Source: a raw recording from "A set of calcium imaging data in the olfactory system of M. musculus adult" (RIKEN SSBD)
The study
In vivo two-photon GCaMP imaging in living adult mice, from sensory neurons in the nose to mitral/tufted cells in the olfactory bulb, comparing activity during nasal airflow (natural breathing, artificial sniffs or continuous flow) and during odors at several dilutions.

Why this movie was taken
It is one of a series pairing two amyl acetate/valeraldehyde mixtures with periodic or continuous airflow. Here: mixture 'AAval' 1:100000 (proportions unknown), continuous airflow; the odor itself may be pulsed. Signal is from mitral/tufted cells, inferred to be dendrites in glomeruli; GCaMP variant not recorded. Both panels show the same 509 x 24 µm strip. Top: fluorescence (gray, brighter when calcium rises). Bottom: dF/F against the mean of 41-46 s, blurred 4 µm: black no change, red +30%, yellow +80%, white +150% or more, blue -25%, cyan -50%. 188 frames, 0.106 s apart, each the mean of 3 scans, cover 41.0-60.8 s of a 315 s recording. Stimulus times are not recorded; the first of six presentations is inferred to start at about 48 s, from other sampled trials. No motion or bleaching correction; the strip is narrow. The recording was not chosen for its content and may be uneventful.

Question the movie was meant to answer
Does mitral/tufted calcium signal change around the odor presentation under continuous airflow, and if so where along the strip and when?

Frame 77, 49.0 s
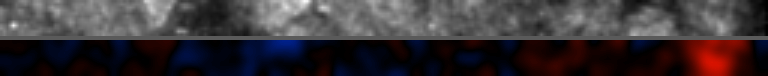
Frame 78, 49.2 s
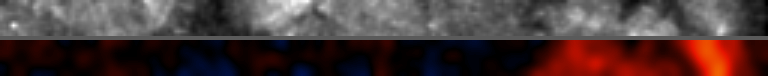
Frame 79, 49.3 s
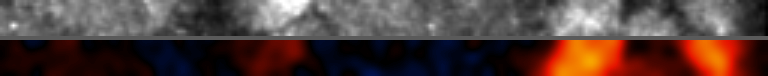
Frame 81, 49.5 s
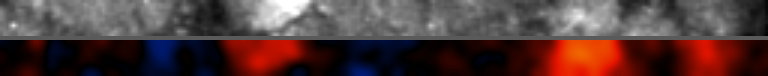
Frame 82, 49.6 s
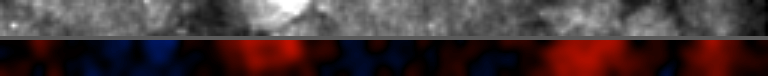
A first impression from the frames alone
Two discrete tuft bursts about 0.6 s apart under continuous airflow. Seen: the second glomerulus rises to about 60% (49.3-49.4 s), returns almost to its mean at 49.7-49.8 s, then reaches nearly 40% at 50.0 s. The end patch repeats in the same order, and the brightest neuropil shares the pause only partly. Notes: the other continuous-flow recording repeats the interval, while periodic flow leaves this glomerulus raised between peaks. Established: sniffing normally paces bulb activity, and external tufted cells and periglomerular inhibition can create bursts. Inference: steady odor drive may be chopped into bursts inside the bulb at close to the sniff period. A pulsed odor, residual breathing or flow oscillation could do the same.

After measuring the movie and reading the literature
Steady airflow, yet one glomerulus responds twice
When a smell reached a mouse's nose in a steady air stream, one cluster of output-cell branches in the olfactory bulb lit up, almost switched off, and lit up again about 0.6 seconds later in both steady-flow recordings, but had no such deep gap in the two recordings with artificial sniffs; the cause is untested.

The cause cannot be tested here: there is no odor valve, concentration, flow or breathing trace, no sensory-input imaging, and one presentation per movie. What can be tested is whether the double response exists, where, and under which flow.

It exists in one glomerulus. Under continuous airflow its mitral/tufted dendrites rise to +118% at 49.33 s, return to baseline at 49.75 s, and rise to +73% at 49.97 s, a rebound of 8.7 noise SD seen in all four half-glomerulus checks. The other continuous-flow movie repeats it (167%, 12%, 109%; interval 0.62 s), giving 2 of 2. It is absent in 2 of 2 periodic movies, where the signal stays at 96% and 59%. Motion, repeated frames and saturation do not explain it, and simulated 3-scan averaging does not create it.

It does not extend to the strip. The end patch pauses clearly in one continuous and one periodic movie; the brightest neuropil pauses weakly in all four. The flow difference therefore belongs to 1 of 3 responding regions. Each movie offers one interval, so no rhythm is shown.

Is steady drive chopped inside the bulb? Three accounts remain. Uneven delivery during a short odor pulse leads, at about 40%: both continuous trials start within 0.1 s of each other while periodic trials shift with sniff phase by about 0.26 s, as a valve-timed response would. Against it, a gap in odor should silence all regions. Burst, inhibition and rebound within the bulb (about 30%) fits the selectivity and the later dip below baseline, but larger first peaks in periodic flow are not followed by a deep pause. Residual flow or breathing (about 20%) fits the interval. The sniff-following region shows no residue in 2 of 2 continuous movies (0.010-0.013 against 0.18-0.19). However, in Con 19 two regions hold a weak component near 0.6 s (p = 0.01 and 0.03, uncorrected), with predicted peaks 0.2-0.3 s away from the bursts in the brightest neuropil.

The nearest paper opened, PMC3027679, found no slow rhythm in rat bulb under continuous odorless flow. Mouse output neurons can follow fluctuating odor (PMC9145232), and human bulb theta is proposed as an internal unit (PMC13330860). What would be new is a doublet in one glomerulus without flow modulation, provided delivery was smooth. The probable source, Iwata et al. 2017, could not be opened and may plot these traces in Fig. 7/S7. The concentration trace and the other five presentations would settle most of this.

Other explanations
1. Bulb-made burst, inhibition, rebound: about 30%. For: pause deepest in one glomerulus; similar interval for two mixtures; 15-23% dip after the response in all four movies, compatible with inhibition. Against: two bursts only; larger first peaks in periodic trials are not followed by a deep pause; no input recorded. Mechanism untested.
2. Residual flow oscillation or breathing: about 20%. For: 0.62-0.64 s is near the 0.60 s pump period; in Con 19 a weak component at 0.57-0.65 s exceeds surrogates in the brightest neuropil (p = 0.01) and end patch (p = 0.03), 2 of 8 region tests, uncorrected; strip-wide, 0.6 s ranks 3rd of 43 periods in Con 19. Against: 0 of 2 Con movies show it in the sniff-following region (p = 0.64, 0.45; 0.010-0.013 against 0.18-0.19 in Per); rank 28th of 43 in Con 17; the Con 19 residue would put brightest-neuropil peaks at 49.06 and 49.66 s, but bursts came at 49.35 and 49.88 s.
3. Sensory-neuron adaptation and recovery, or off-response: about 8%. Not separable from 1 here.
4. Motion, splice, saturation, averaging or noise: about 2%.

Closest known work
Nearest opened: PMC3027679, rats with controlled nasal flow. Same: continuous against modulated flow. Different: continuous odorless flow gave no slow field-potential rhythm (27 trials, 3 rats); it cites Sobel and Tank 1993 (not opened) for continuous mitral firing. Left as new: a two-burst odor response in one glomerulus under continuous flow, 2 of 2 trials, if not caused by delivery.
PMC13330860 (opened): in human bulb a sniff aligns 2-8 Hz theta that organizes odor responses. Same idea of internal pacing; different species, signal and frequency (about 1.6 Hz here, from one interval).
PMC9145232 (opened): mouse mitral/tufted cells follow odor pulses at 2-20 Hz; shows a delivery explanation is plausible.
PMC8059884 (opened): glutamate input to mitral/tufted cells is adapting, facilitating or biphasic and matches calcium; shows an input origin is plausible; sniffed inhalation.
PMC7378796 (opened): respiration locking and GCaMP6f kinetics; no continuous-flow doublet in passages read.
PMC8127944 (opened): glomeruli and odor plumes; one passage returned.
PMC3578271 (abstract only): juxtaglomerular neurons signal odor onset and offset.

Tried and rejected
- Motion or focus: shifts too small. Repeated frames: none.
- 3-scan averaging or aliasing of fast ripple: does not produce the doublet in simulation; only a real modulation near 2 Hz or slower resembles it.
- Strong residual pumping: not found in the sniff-following region in 2 of 2 Con movies, found by the same fit in 2 of 2 Per. A weak residue in Con 19 is not rejected.
- Two separate dendrite populations, one per burst: burst maps along the strip correlate 0.81 and 0.94.
- A pause specific to continuous flow in all responding regions: rejected; it holds for 1 of 3 regions.
- Repeated order end patch then glomerulus: holds at second peak in only 1 of 2 Con movies.
- A check's pixel fraction (21%) for Con 17 was discarded: trough frames were one too late; corrected in a check.
- Other five presentations and other dilutions: files hold only 41.0-60.8 s.

